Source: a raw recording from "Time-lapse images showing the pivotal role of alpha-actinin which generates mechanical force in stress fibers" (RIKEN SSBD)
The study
The authors use mouse C2C12 myoblasts expressing either an shRNA against all four isoforms of the actin crosslinker alpha-actinin (a knockdown, not a knockout) or a non-targeting shRNA. The collection holds confocal movies of stress fibers, FRAP of GFP-actin, and 4-hour phase-contrast movies of sparse cells on fibronectin-coated glass or 2.3 kPa polyacrylamide gel.

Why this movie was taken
It is one of several recordings of a single-cell migration assay, made so that control and knockdown cells can be compared on stiff and soft substrates. This one shows non-targeting control cells, seeded sparsely on the soft 2.3 kPa fibronectin-coated gel and grown overnight. Grey is phase contrast (37 °C, 5% CO2); there is no fluorescence. Single panel, 0.441 µm per pixel, field 353 x 265 µm; 25 frames, 10 min apart, 0 to 240 min. No stimulus or drug is recorded. Of 7 focal planes 2 µm apart, only the sharpest overall is shown, so some cells may be out of focus. Contrast is fixed and bright halos can clip; drift and background are uncorrected. Stationary blurred rings or shading are probably out-of-focus material or optics, and a brightness change across the whole field is probably instrumental (both inferred).

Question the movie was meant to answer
Do control myoblasts on a soft gel move or change shape over four hours, and if so how?

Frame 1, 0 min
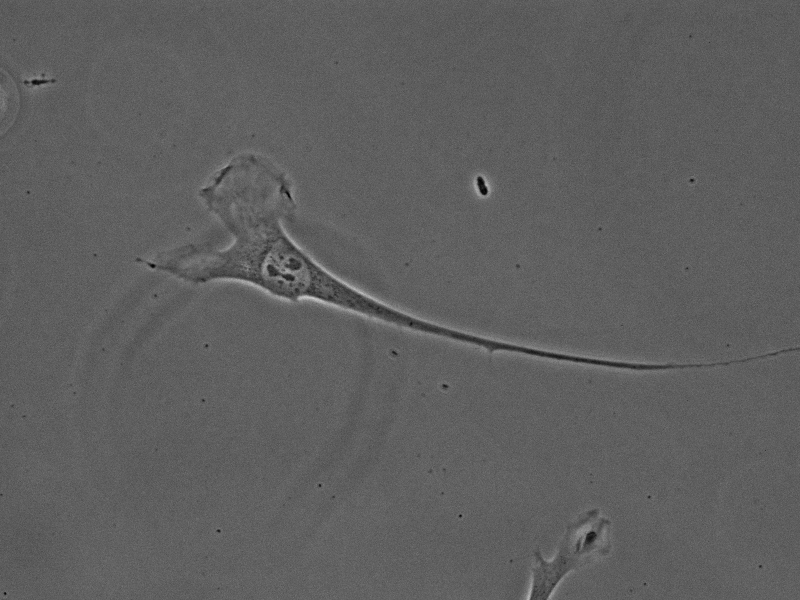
This movie follows single C2C12 myoblasts, muscle precursor cells, crawling on a soft fibronectin-coated gel. Such a cell normally pushes out its front by polymerising actin, grips fibronectin through integrins, and pulls its body and tail forward with myosin II acting on actin bundles that alpha-actinin crosslinks. These control cells keep their alpha-actinin, so they give the baseline for asking how that machinery moves and shapes a cell on a compliant substrate, where adhesions and stress fibers generally mature less than on glass. Phase contrast shows none of these proteins directly.

The main cell is already strongly polarised in shape. Two thin, flat protrusions, a broad fan and a narrower pointed arm, spread from the same end of the body, and dark spots and folds at their margins are probably ruffles or thickened edges. The nucleus, with several prominent nucleoli, sits just behind them. From the opposite side a process tapers for more than 200 µm and leaves the field; a small side spur may mark a remaining attachment. This looks like a migrating cell trailing an unretracted tail while two fronts compete, but a single frame cannot show direction. A second cell, only partly in view, also ends in a flattened, lamella-like protrusion.

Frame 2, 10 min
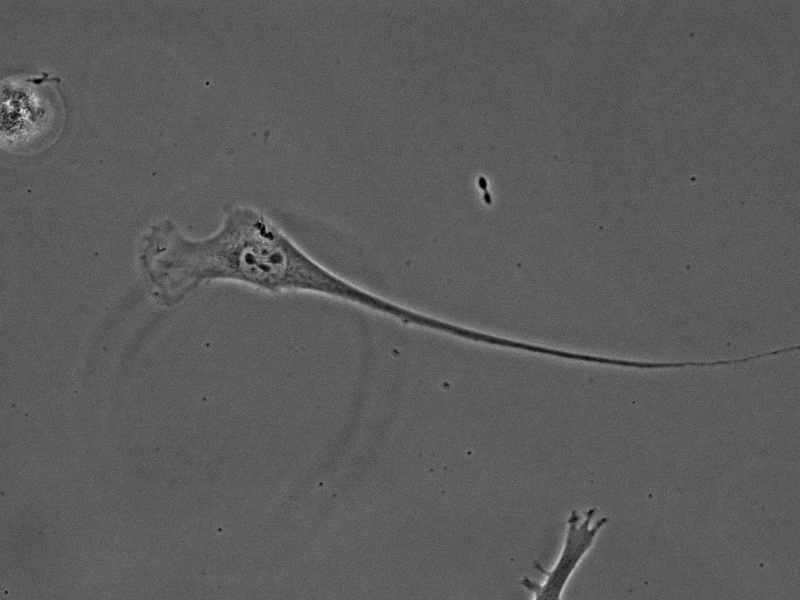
The balance between the main cell's two fronts tips: the broad fan collapses and the narrow arm becomes the leading lamella. The fan's outer edge withdraws by roughly 25 µm, leaving a short, blunt shoulder beside the nucleus. The arm opens into a fan nearly 40 µm wide, although its tip hardly advances. Rac-driven Arp2/3 actin assembly has probably shifted to this front, while the losing one let go of fibronectin and was drawn in by myosin II. The dark clump beside the nucleus may be its folded membrane, though debris is possible.

The nucleus moves about 10 µm toward the new front while the tail stays stretched out of the field, so the body advances before the rear releases. This supports the earlier reading of direction.

The second cell loses its flat lamella, leaving short finger-like projections that reach about as far as the old edge. They could be retraction fibres at remaining attachments or new protrusions. Ahead of the main cell and far from both cells, a rounded, granular body, possibly a loosely attached or dying cell, drifts into view at the edge of the field.

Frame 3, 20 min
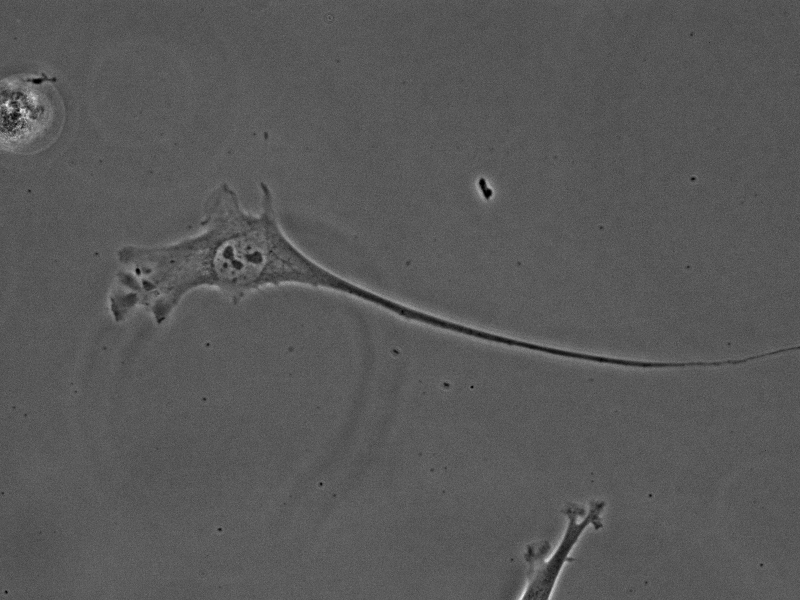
The main cell keeps crawling in the same direction, with front and nucleus advancing together. The leading edge gains about 13 µm and the nucleus about 10 µm, while the tail stays stretched out of the field, so its rear adhesions probably still hold. The smooth front fan breaks into lobes with dark corners and wedge-shaped folds behind them. These are probably ruffles: lamellipodial membrane that failed to stay anchored to fibronectin and folded back, with the corners perhaps still gripping.

The losing front is not dead. The blunt shoulder sends out a thin veil and a narrow spike, each reaching about 10–15 µm beyond its previous edge, so local actin assembly has probably restarted there. The dark clump has gone, which favours a transient membrane fold over fixed debris. The body around the nucleus also looks broader and flatter.

The second cell's fingers now end in dark, ruffled tufts about 4 µm farther out, so they are probably active protrusions. A second ruffled veil opens on its flank.

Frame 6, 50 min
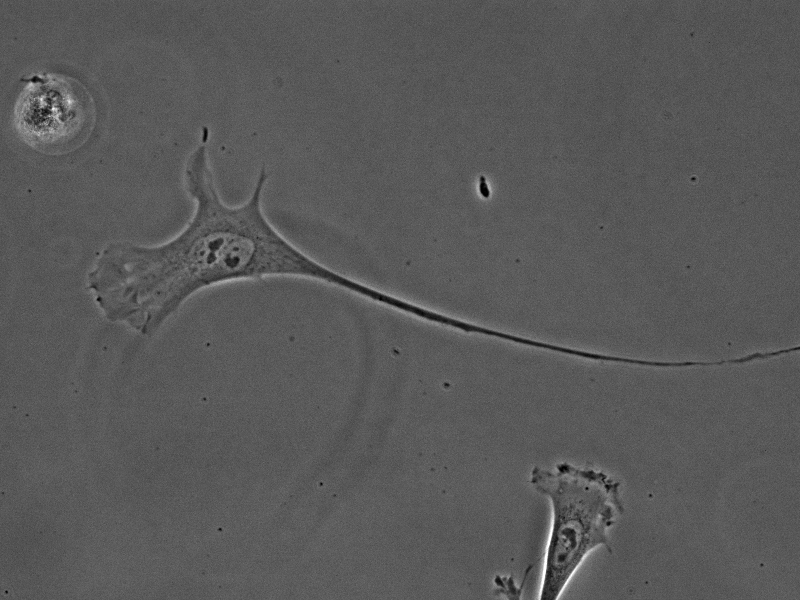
The main cell's two fronts are trading dominance in a see-saw, which slows its net progress. By 30 min the leading fan has shrivelled into a narrow, folded spike while the side shoulder spreads a thin fan roughly 35 µm out. Ten minutes later the roles reverse: the side fan collapses to a thin fibre and dark knobs, probably a residual attachment and crumpled membrane, as the original front re-spreads. By 50 min that front is broad again, about 10 µm beyond its 20 min position, yet the side arm is also regrowing, so the two need not always oppose each other. The fronts may compete for limited actin, membrane tension or Rac activity, with weak adhesion making each lamella short-lived.

The nucleus shifts about 8 µm toward the side fan, then elongates and creeps only about 4–5 µm in 20 min. The tail stays stretched out of the field, possibly restraining the body.

The second cell migrates more efficiently: its finger-like tip widens into one ruffled lamella, and its nucleus enters view, moving roughly 17–19 µm per 10 min behind it. A side branch shrinks to a tuft on a thin strand.

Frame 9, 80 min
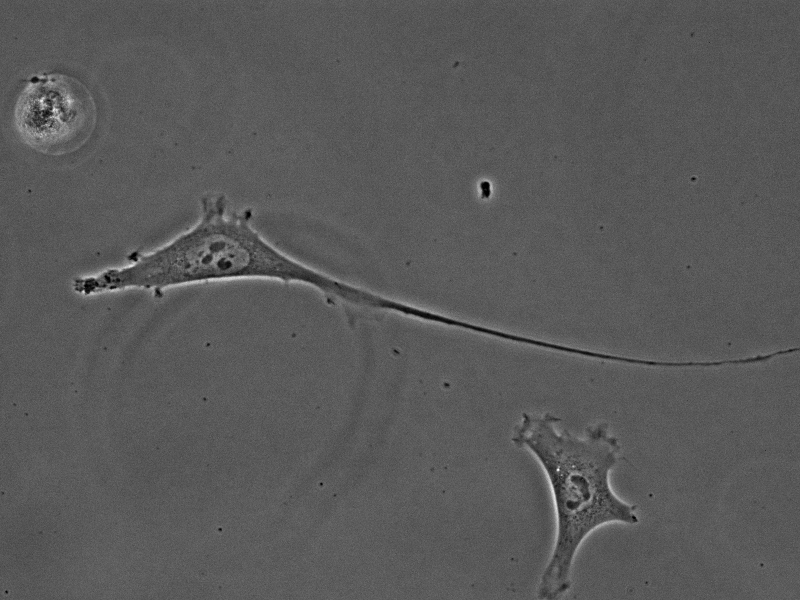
The main cell now loses both of its competing fronts, so protrusion continues without net travel. By 60 min its leading lamella stretches about 16 µm farther forward but narrows; it then crumples into a spike with dark, knobbly ends. The side arm draws back about 25 µm by 70 min and regrows only short fingers. Myosin II probably reeled in membrane whose adhesions failed. By 80 min a thin veil emerges from the tail's base, so protrusive actin assembly has probably restarted toward the rear. The nucleus creeps about 5 µm forward by 60 min and slips back almost as far, and the tail still stretches out of the field.

The second cell frees its rear between 60 and 70 min: its rear end enters view and the tufted side branch disappears. Its nucleus advances about 14 and then 10 µm, but stalls after 70 min as the rear re-extends about 14 µm and the front ruffles. Its margins bow inward between the front, a dark-tipped lateral arm and the rear, as expected when contractile tension pulls edges between anchored corners. Tail release therefore has not given it sustained migration.

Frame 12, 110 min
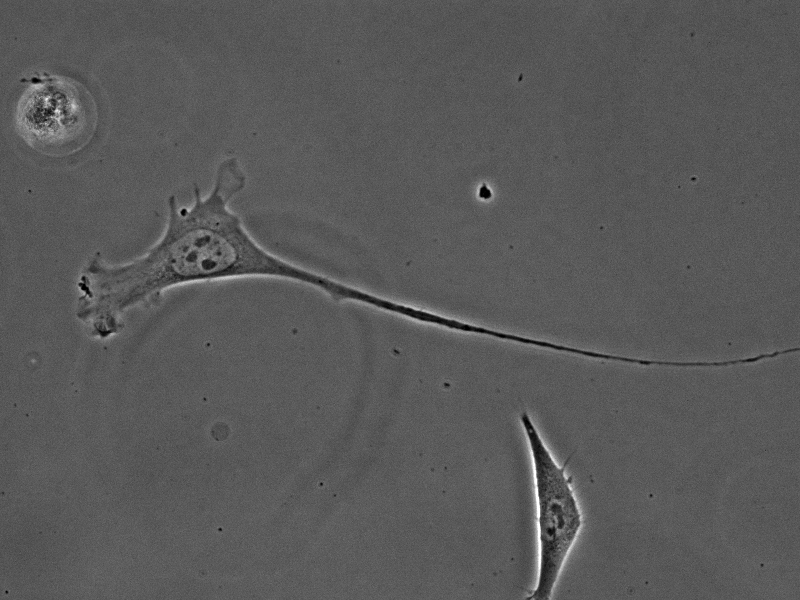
The main cell swaps its dead front for a new one and regains a little ground. By 90 min the crumpled leading spike has thinned to a 30 µm strand still held at its tip, probably a retraction fibre on a surviving adhesion, while the side front ruffles broadly. By 100 min a fan has respread over the strand's path; its edge then partly ruffles again, and the side front narrows into thin arms, one tipped by a flat veil. The nucleus advances only about 7 µm. The veil at the tail's base travels nearly 50 µm outward along the tail in 20 min, then collapses. Its speed, about 2.5 µm/min, and flared shape resemble the actin waves that run along neurites at 2–3 µm/min (PMC5741660), though actin is not visible here. The tail remains stretched.

The second cell is pulled both ways and then recoils. Its narrowing front still gains about 18 µm by 100 min, but its nucleus has already slid about 9 µm rearward as the rear spreads out of view. By 110 min the front snaps back about 18 µm, the 30 µm lateral arm disappears and the nucleus slides some 7 µm more. The body becomes a thicker, halo-edged spindle with fine side fibres. The final recoil fits myosin II contraction after adhesions failed, but the earlier slide needs another cause, perhaps traction from the rear.

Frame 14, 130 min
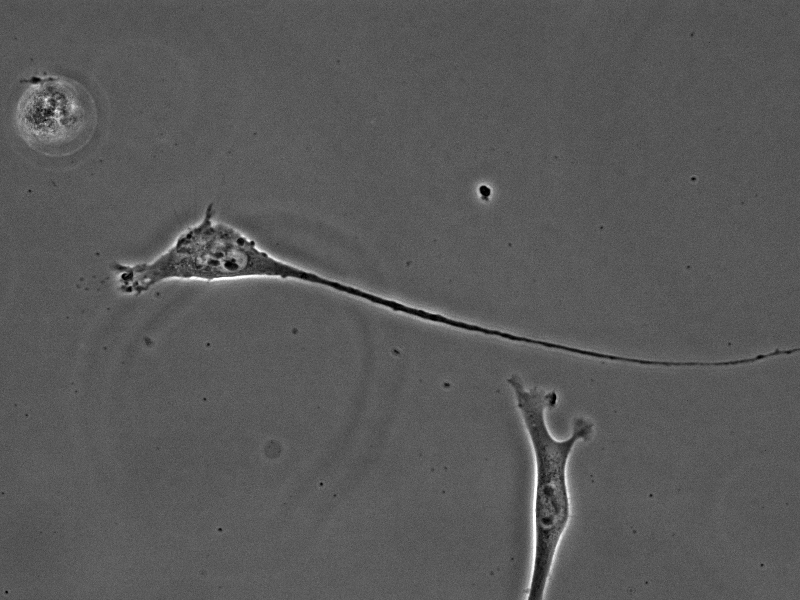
The main cell loses its grip at both fronts and contracts toward its tail. At 120 min the balance first tips again: the side front spreads about 35 µm wide with dark ruffles while the leading front tapers to a point. By 130 min the side fan has shrunk to a spike, having withdrawn about 20 µm, and the leading tip is a knobbly stump about 13 µm farther back. The nucleus shifts about 8 µm tailward, and the body becomes compact and halo-edged, so probably thicker. Myosin II tension probably exceeded what the adhesions could hold; dots beyond the stump may be membrane left on fibronectin. Early mitotic rounding is possible, but nucleoli are still visible. The tail remains stretched out of the field and is probably still anchored.

The second cell recovers from its recoil. Its front re-extends about 17 µm, first as a veil beside a thin side arm, then as a branched arm with ruffled tips. Its nucleus follows only after 120 min, by about 6 µm, and its two large nucleoli stay distinct.

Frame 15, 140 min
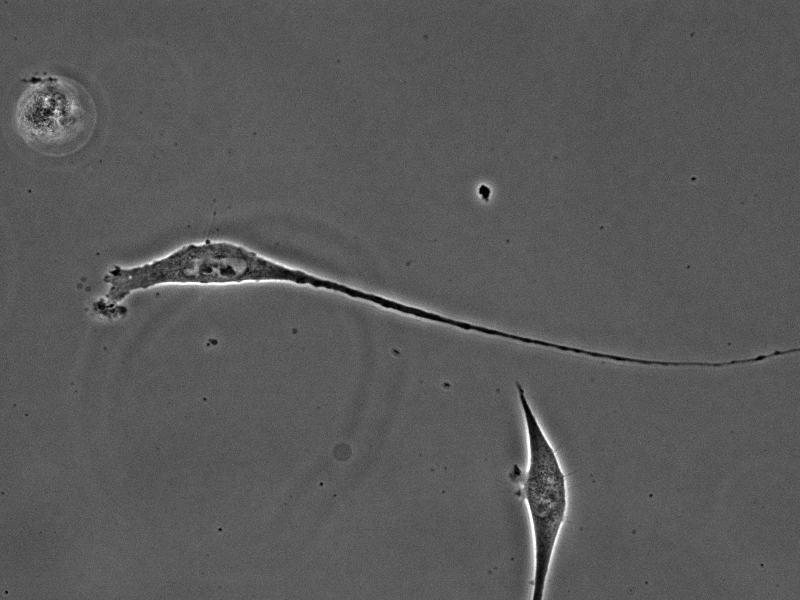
The main cell has dropped its side front and put its protrusive activity back into the original one. The side spike is gone and that margin has drawn in about 10 µm, leaving only hair-thin strands, probably retraction fibres on a few surviving adhesions. The knobbly leading stump has become a forked tip with a ruffled lobe about 10 µm farther out, so actin assembly has probably restarted there. The body slims into a spindle and the nucleus elongates along the front–tail axis but hardly advances. Visible nucleoli and this re-elongation make early mitotic rounding unlikely. The tail still stretches out of the field.

The second cell changes inside its nucleus: the two large, dark nucleoli, distinct 10 min ago, have broken up into a fine mottle, although the surrounding granules remain sharp. Nucleolar disassembly is among the earliest steps of prophase in other vertebrate cells (PMC8823707), so this cell is probably entering mitosis. At the same time it loses its branched front: the ruffled side arm withdraws about 17 µm and the main arm narrows to a point held near its former tip, so probably one adhesion survives. The nucleus edges roughly 5 µm toward that point, perhaps pulled by myosin II. A new dark tuft beside the nucleus is probably a fresh lateral ruffle.

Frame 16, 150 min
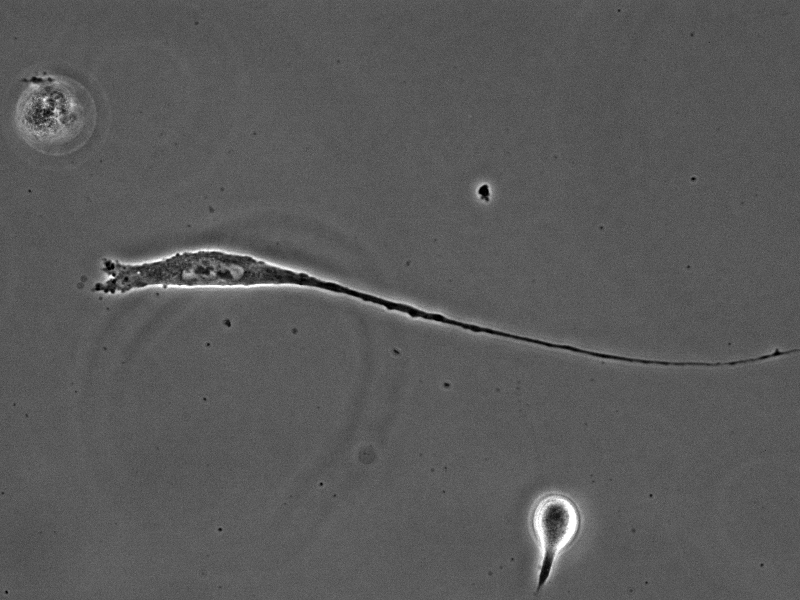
The second cell rounds up, most probably because it has entered mitosis. Its pointed front withdraws about 55 µm, the lateral tuft disappears, and the body, about 12 µm farther back, becomes a thick, bright-haloed teardrop in which no nucleus can be made out. Following the break-up of its nucleoli, this fits mitotic rounding, in which focal adhesions are dismantled while the actomyosin cortex stiffens. The rear process also shortens, with its end now in view, and probably still tethers the cell; dividing cells often round up on such a thin remaining process. Simple release of the front anchor under myosin II tension could also give a recoil, but would not explain the nuclear change. Death is possible, though no obvious blebbing or fragmentation is visible.

The main cell stays stalled. Its forked front becomes two ruffled tufts without gaining ground, while the side strands vanish and that margin flattens by about 4 µm, completing loss of the side front. The nucleus barely moves and the long tail holds.

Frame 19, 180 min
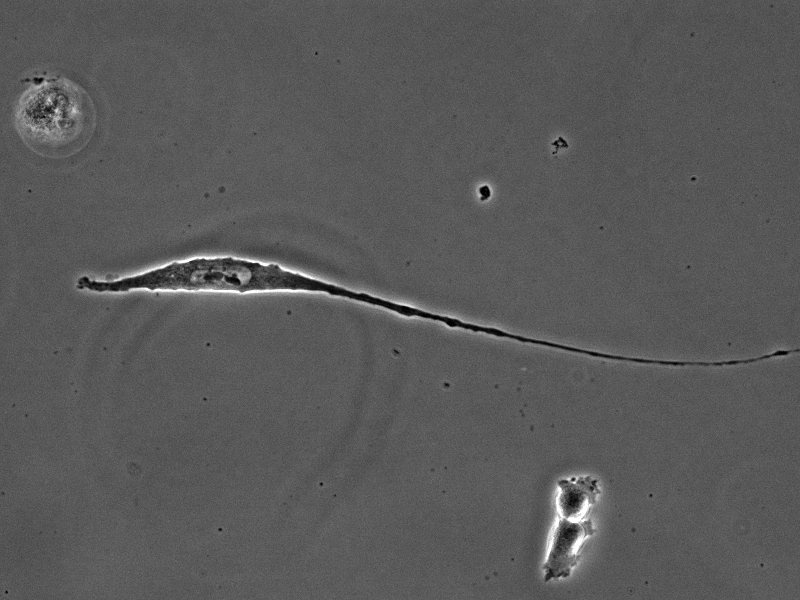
The second cell divides: by 160 min it has drawn in its tapering process and become a sphere about 20 µm across, and by 170 min a furrow has split it into two similarly sized round daughters. In animal cells, RhoA-driven actin and myosin II close the furrow. Only about 20 min separate the first rounding from the furrow, so no long mitotic arrest occurred. The daughters separate roughly along the mother's long axis, a direction that retained attachments may set. By 180 min both are respreading, with ruffled lamellae at their outer ends and sides, while a narrow waist still joins them, so abscission is probably incomplete.

The main cell remains stalled in interphase, its nucleoli visible. Its two front tufts merge into one narrow process whose knobbed tip gains only about 7 µm; the nucleus barely moves and the tail holds.

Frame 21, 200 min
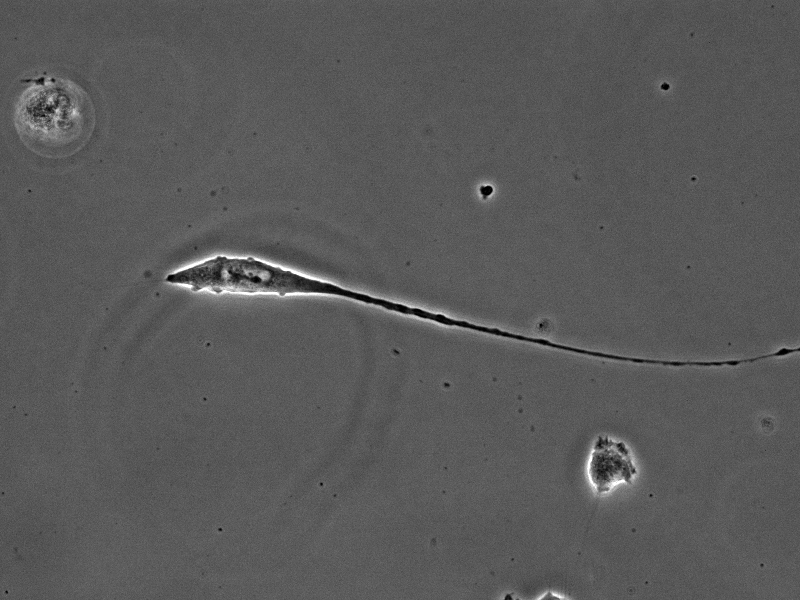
The two daughters pull each other apart. By 190 min each has spread a ruffled front facing away from its sister, stretching the waist into a thin bridge; by 200 min a gap of roughly 50 µm separates them. The fully visible daughter's front gains about 10 µm per 10 min, while its rear snaps in by about 20 µm and the body becomes compact, as expected when tension is suddenly released. A faint thread still points toward the sister, now mostly out of view. It could be a drawn-out bridge or a retraction fibre, so the bridge has failed or thinned drastically, but abscission is unproven. Opposed crawling probably supplied the force: fibroblast daughters pull on their substrate as they part, which is thought to thin and break the bridge (PMC9730121). Whether ESCRT-III-mediated cutting took part cannot be seen.

The main cell loses its last front: the tip withdraws about 6 µm, then over 30 µm, and the nucleus shifts about 11 µm tailward. Its surviving front adhesion probably yielded to myosin II tension against the still-anchored tail. Nucleoli remain visible, arguing against mitotic rounding so far.

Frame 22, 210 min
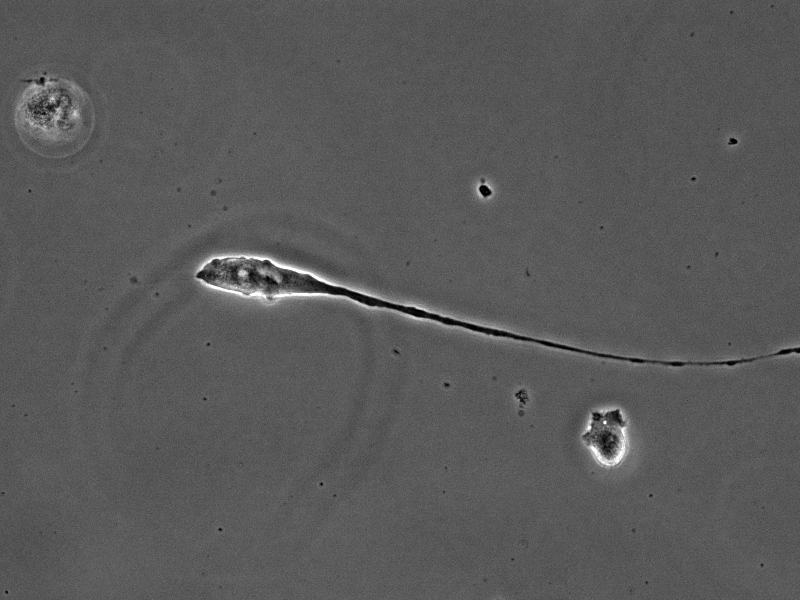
The fully visible daughter completes its visible separation and crawls off as a polarised cell. The thread toward its sister is gone and the sister has left the view, so the link has broken or become too thin to see, though phase contrast still cannot prove abscission. The daughter's front and rear both advance about 13 µm, and its front splits into dark ruffled lobes, with another on one side. The rear is now smooth and rounded. Actin assembly is probably concentrated opposite the old division site, while a contractile, weakly attached rear follows without leaving a tail.

The main cell keeps contracting toward its tail: its blunt tip withdraws another 15 µm and the body shortens and thickens around the nucleus, with only small marginal bumps and no new lamella. The tail hardly changes course, so it probably stays anchored while myosin II draws in the unattached front. Nuclear detail is now harder to read, so early mitotic rounding is again possible, but the body is not spherical.

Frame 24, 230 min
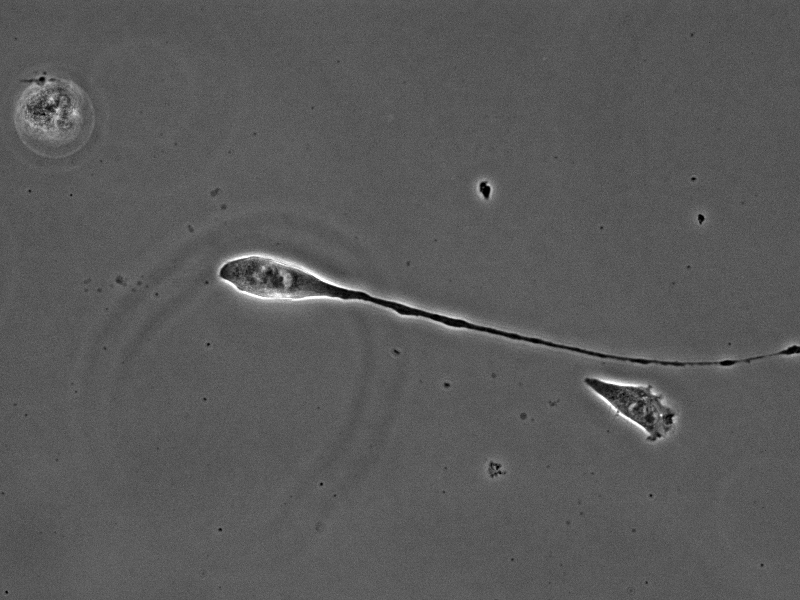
The visible daughter turns and swaps its front for a rear, so the polarity it set up after division was short-lived. By 220 min its old front still ruffles, but a second ruffled edge has opened on one flank while the opposite margin stays smooth. By 230 min the flank has won: it is a broad, dark-ruffled lamella that has gained about 10 µm per frame, and the old front has narrowed into a pointed tail still near its former position. The 210 min picture of a tailless crawler therefore no longer holds. Rac-driven actin assembly has probably moved to the flank, while the old front's adhesions became a rear anchor. The daughter also flattens as it respreads. The main cell's tail lies nearby, but no contact is visible, so contact repulsion is unproven.

The main cell's retraction slows: its blunt tip withdraws about 7 µm, then 4 µm, and its margin smooths without a new lamella. The elongated body and visible internal nuclear detail argue against mitotic rounding, and the tail still holds.

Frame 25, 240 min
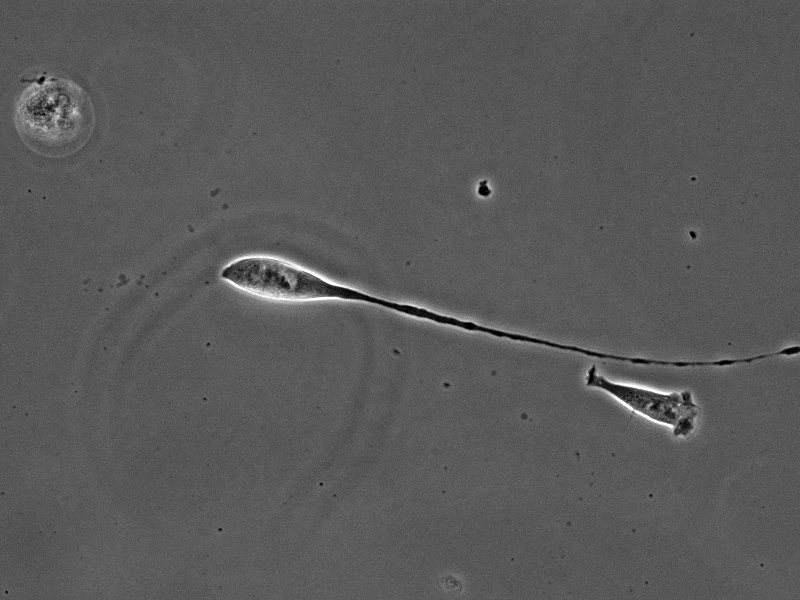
The daughter keeps crawling on the flank-derived front chosen by 230 min, but its abandoned front comes back to life. The new lamella gains another 9 µm or so and splits into two dark ruffled lobes, the nucleus follows by roughly 8 µm, and the body narrows as it stretches. Meanwhile the pointed tail, almost fixed in place, opens into a ruffled tuft about 9 µm across on a thin neck. Actin assembly has probably restarted there, so this end is not just a passive rear anchor. The tuft reaches within about 5 µm of the main cell's tail without visible contact, and the main front still points away.

The main cell's retraction has nearly stopped, with its tip shifting only 1–2 µm and no new lamella forming. Contraction is probably balanced against the anchored tail.

Over four hours these control cells kept changing shape and polarity, but short-lived fronts made their travel intermittent.

